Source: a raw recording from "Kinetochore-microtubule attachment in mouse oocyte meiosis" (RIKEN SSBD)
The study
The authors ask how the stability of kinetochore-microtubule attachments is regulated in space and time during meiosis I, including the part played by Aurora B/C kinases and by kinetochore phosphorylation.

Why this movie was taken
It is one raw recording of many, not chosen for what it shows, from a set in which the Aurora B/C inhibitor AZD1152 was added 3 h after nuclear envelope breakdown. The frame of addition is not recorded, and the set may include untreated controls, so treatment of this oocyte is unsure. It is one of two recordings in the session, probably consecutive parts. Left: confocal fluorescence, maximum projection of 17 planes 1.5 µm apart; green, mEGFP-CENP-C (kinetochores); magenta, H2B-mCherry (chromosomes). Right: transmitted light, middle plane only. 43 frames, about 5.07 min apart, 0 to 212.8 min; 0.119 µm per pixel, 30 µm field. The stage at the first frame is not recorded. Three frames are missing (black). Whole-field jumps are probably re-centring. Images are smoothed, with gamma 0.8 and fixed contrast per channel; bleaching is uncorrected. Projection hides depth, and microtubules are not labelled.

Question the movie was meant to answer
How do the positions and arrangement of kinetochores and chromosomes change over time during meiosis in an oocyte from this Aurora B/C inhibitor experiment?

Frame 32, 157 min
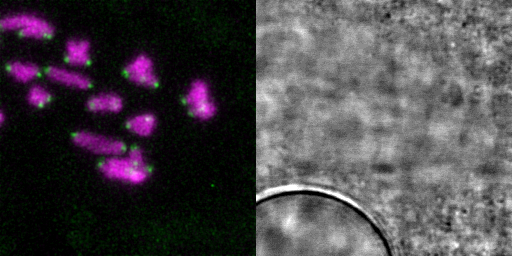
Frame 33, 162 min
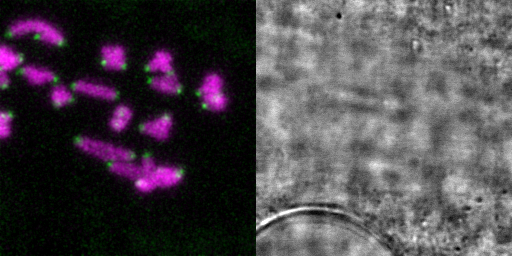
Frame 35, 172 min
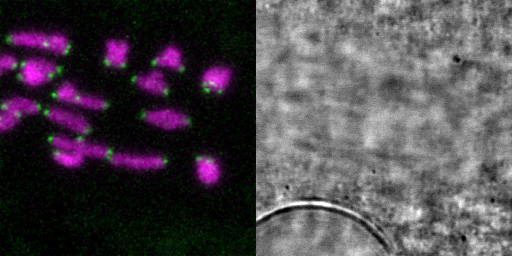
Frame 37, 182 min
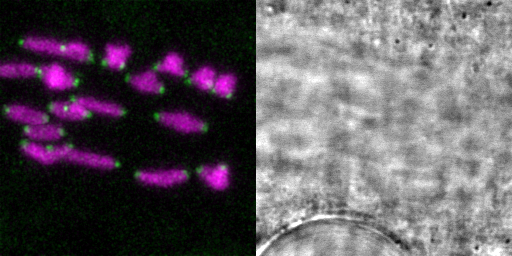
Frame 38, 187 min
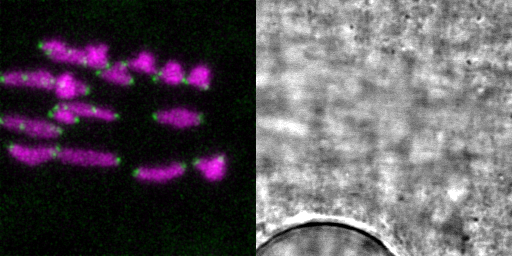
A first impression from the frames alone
Bivalents look strongly bioriented while far from a common equator, and strength of stretch does not predict position. Seen: from 157 min CENP-C foci sit at the tips of bivalents 5-7 µm long that share one axis, while their centres stay scattered along it. The rim and elongated bivalents lie end to end at 172 min, and the wedge-shaped one stays stretched for about 20 min some distance from the main group. The rim bivalent later moves inward at nearly constant length. Established: balanced poleward pulls stretch bivalents. Inference: tension and axial centring may be set by separate mechanisms, with length-independent pulling on kinetochore fibres and later centring by motors or sliding bundles.

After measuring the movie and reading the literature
Two paired chromosomes stretch before lining up
In one mouse oocyte, about two to three hours after the nucleus breaks down, two chromosome pairs are stretched along the common axis while lying roughly 8-18 µm from the middle of the other stretched pairs that could be scored, but without visible spindle poles this cannot show that tension and centring are controlled separately.

In meiosis I each chromosome pair, or bivalent, must be pulled towards both poles and gathered at the spindle's middle. The first reader saw pairs that looked pulled both ways while far from a common middle, and suggested that tension and centring are separate.

The tests that would decide this cannot be run: there is no pole or microtubule label, no depth, no perturbation and no later recording of this oocyte. The one dynamic test available went against the claim. With a changing reference group the rim bivalent seemed to approach from 15 to 10 µm. With one fixed bivalent as reference, it stays at 13.0-13.9 µm in frames 35-42 and reaches 12.0 only at frame 43. Centring at constant length is therefore not shown.

What is seen is narrower. Two bivalents of the 5-8 scored per frame, in one oocyte, have CENP-C at both tips, are at least 5 µm long and lie more than 8 µm from the median of the other stretched pairs: the rim one in 9 of 9 frames (35-43), the wedge-shaped one in 6 of 9 (35-40). Leaving out any one reference pair does not remove this. The third, elongated bivalent is only 2-8 µm off. The wedge-shaped one shortens to 2.9 µm by the end. The pattern starts nearer 167 than 157 min. Length and position show no reliable relation, but too few bivalents were measured to claim independence.

Projection cannot lengthen a tilted pair, so the rim and wedge stretch is real as a minimum, but overlap may spoil some other pairs, and the left part of the group is outside the field until about frame 39.

The likely cause, untested, is the normal stretching phase. Nuclear breakdown is at about 35-41 min, so these frames are about 1.9-2.9 h later, probably before the drug added at 3 h. A secondary account places 3 h in the middle of that phase. The outliers may be held by local fibres: compact bivalents seem to face a focus level with the wedge one, but that marker is weak, since a movie with no axis shows similar facing.

None of 3 other movies gives a clear repeat; L2 has a weak resemblance in two frames. The nearest paper opened describes stretching without a congression belt in Sgol2-null oocytes. What remains is two bivalents in one probably untreated oocyte. The source paper and two tracking papers were not read. 3D kinetochore pairs with labelled poles would settle whether each outlier is centred on its own fibres.

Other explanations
1. Local attachment (about 45% for the wedge, 30% for the rim bivalent): each is centred on its own fibres, for example between a pole and a secondary organising centre. For: they lie far from the group near the edge of the smooth zone; the wedge one later collapses. Facing directions of compact bivalents in frames 39-43 converge at x = 137-191 px, level with or inside it. Against: that convergence scatters, failed at frame 36 (y = -84), and L13 shows inward facing with no axis. Untested.
2. Separate control of tension and centring in one bipolar spindle (about 6%): needs attachment to the two main poles with unequal fibres, then centring at constant length. Against: the rim bivalent's approach is not supported with a fixed reference, so the key evidence is missing. Rim length is steady (mean 5.86 µm, CV 3.4%, frames 38-43), but so is its position for most of that time.
3. Projection: tilt can only shorten a pair, so it cannot create a 5-7 µm rim or wedge bivalent, but overlap of two bivalents could make false pairs (likely for some 8-9 µm 'others'; possible for the elongated one). Tilt could cause the wedge's final shortening. An oblique axis or a curved group could alter offsets, but not easily by 9-18 µm.
4. Aurora B/C inhibition (about 7%): timing argues against it; the addition time is not recorded.
5. Lasting misalignment: this oocyte's later recording was not available. L9, a different oocyte, reaches a plate and anaphase, which does not settle it.

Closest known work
Nearest opened: PMC3816256 (Sgol2). Same: live mouse oocyte meiosis I; Sgol2-null oocytes show chromosomes visibly stretching on the microtubule ball instead of forming a prometaphase belt, so the order of congression then biorientation is lost. Differs: a mutant with excess stretching; wild type is described as congressing first. Left as new: only two stretched off-group bivalents in one probably untreated oocyte.
PMC12457643 (Kif11; opened): relates inter-kinetochore distance to radial position at the equator and says stretched chromosomes align there; axial distance not plotted in the passages read. It cites Kitajima 2011 and Takenouchi 2024, not opened.
PMC7363986 (opened): describes the source paper's stretching phase; no position analysis in the passages read.
PMC5665484 (opened): bivalent length as tension, reduced by monastrol; not against position.
PMC6063951 (opened): asymmetry of centromere-kinetochore stretch; different question.
PMC7475649 (opened): review of CENP-E and congression in mitosis; its references include congression before biorientation, the reverse order.
PMC3220673 (opened): checkpoint with one bivalent; not relevant to position.

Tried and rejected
- Rim bivalent approaching the plate at constant length: first accepted from a check, rejected after a check with a fixed reference.
- Length-position correlation: driven by one bivalent and repeated measures.
- Pole position from facing directions: scattered or ill-conditioned; L13 shows facing without an axis.
- Transmitted-light smooth zone as a spindle midpoint: left end outside the field, right edge weak.
- L2 as a repeat: its other bivalents are spread as widely.
- Two further searches were refused at the limit, so Kitajima 2011 and Takenouchi 2024 were not read.

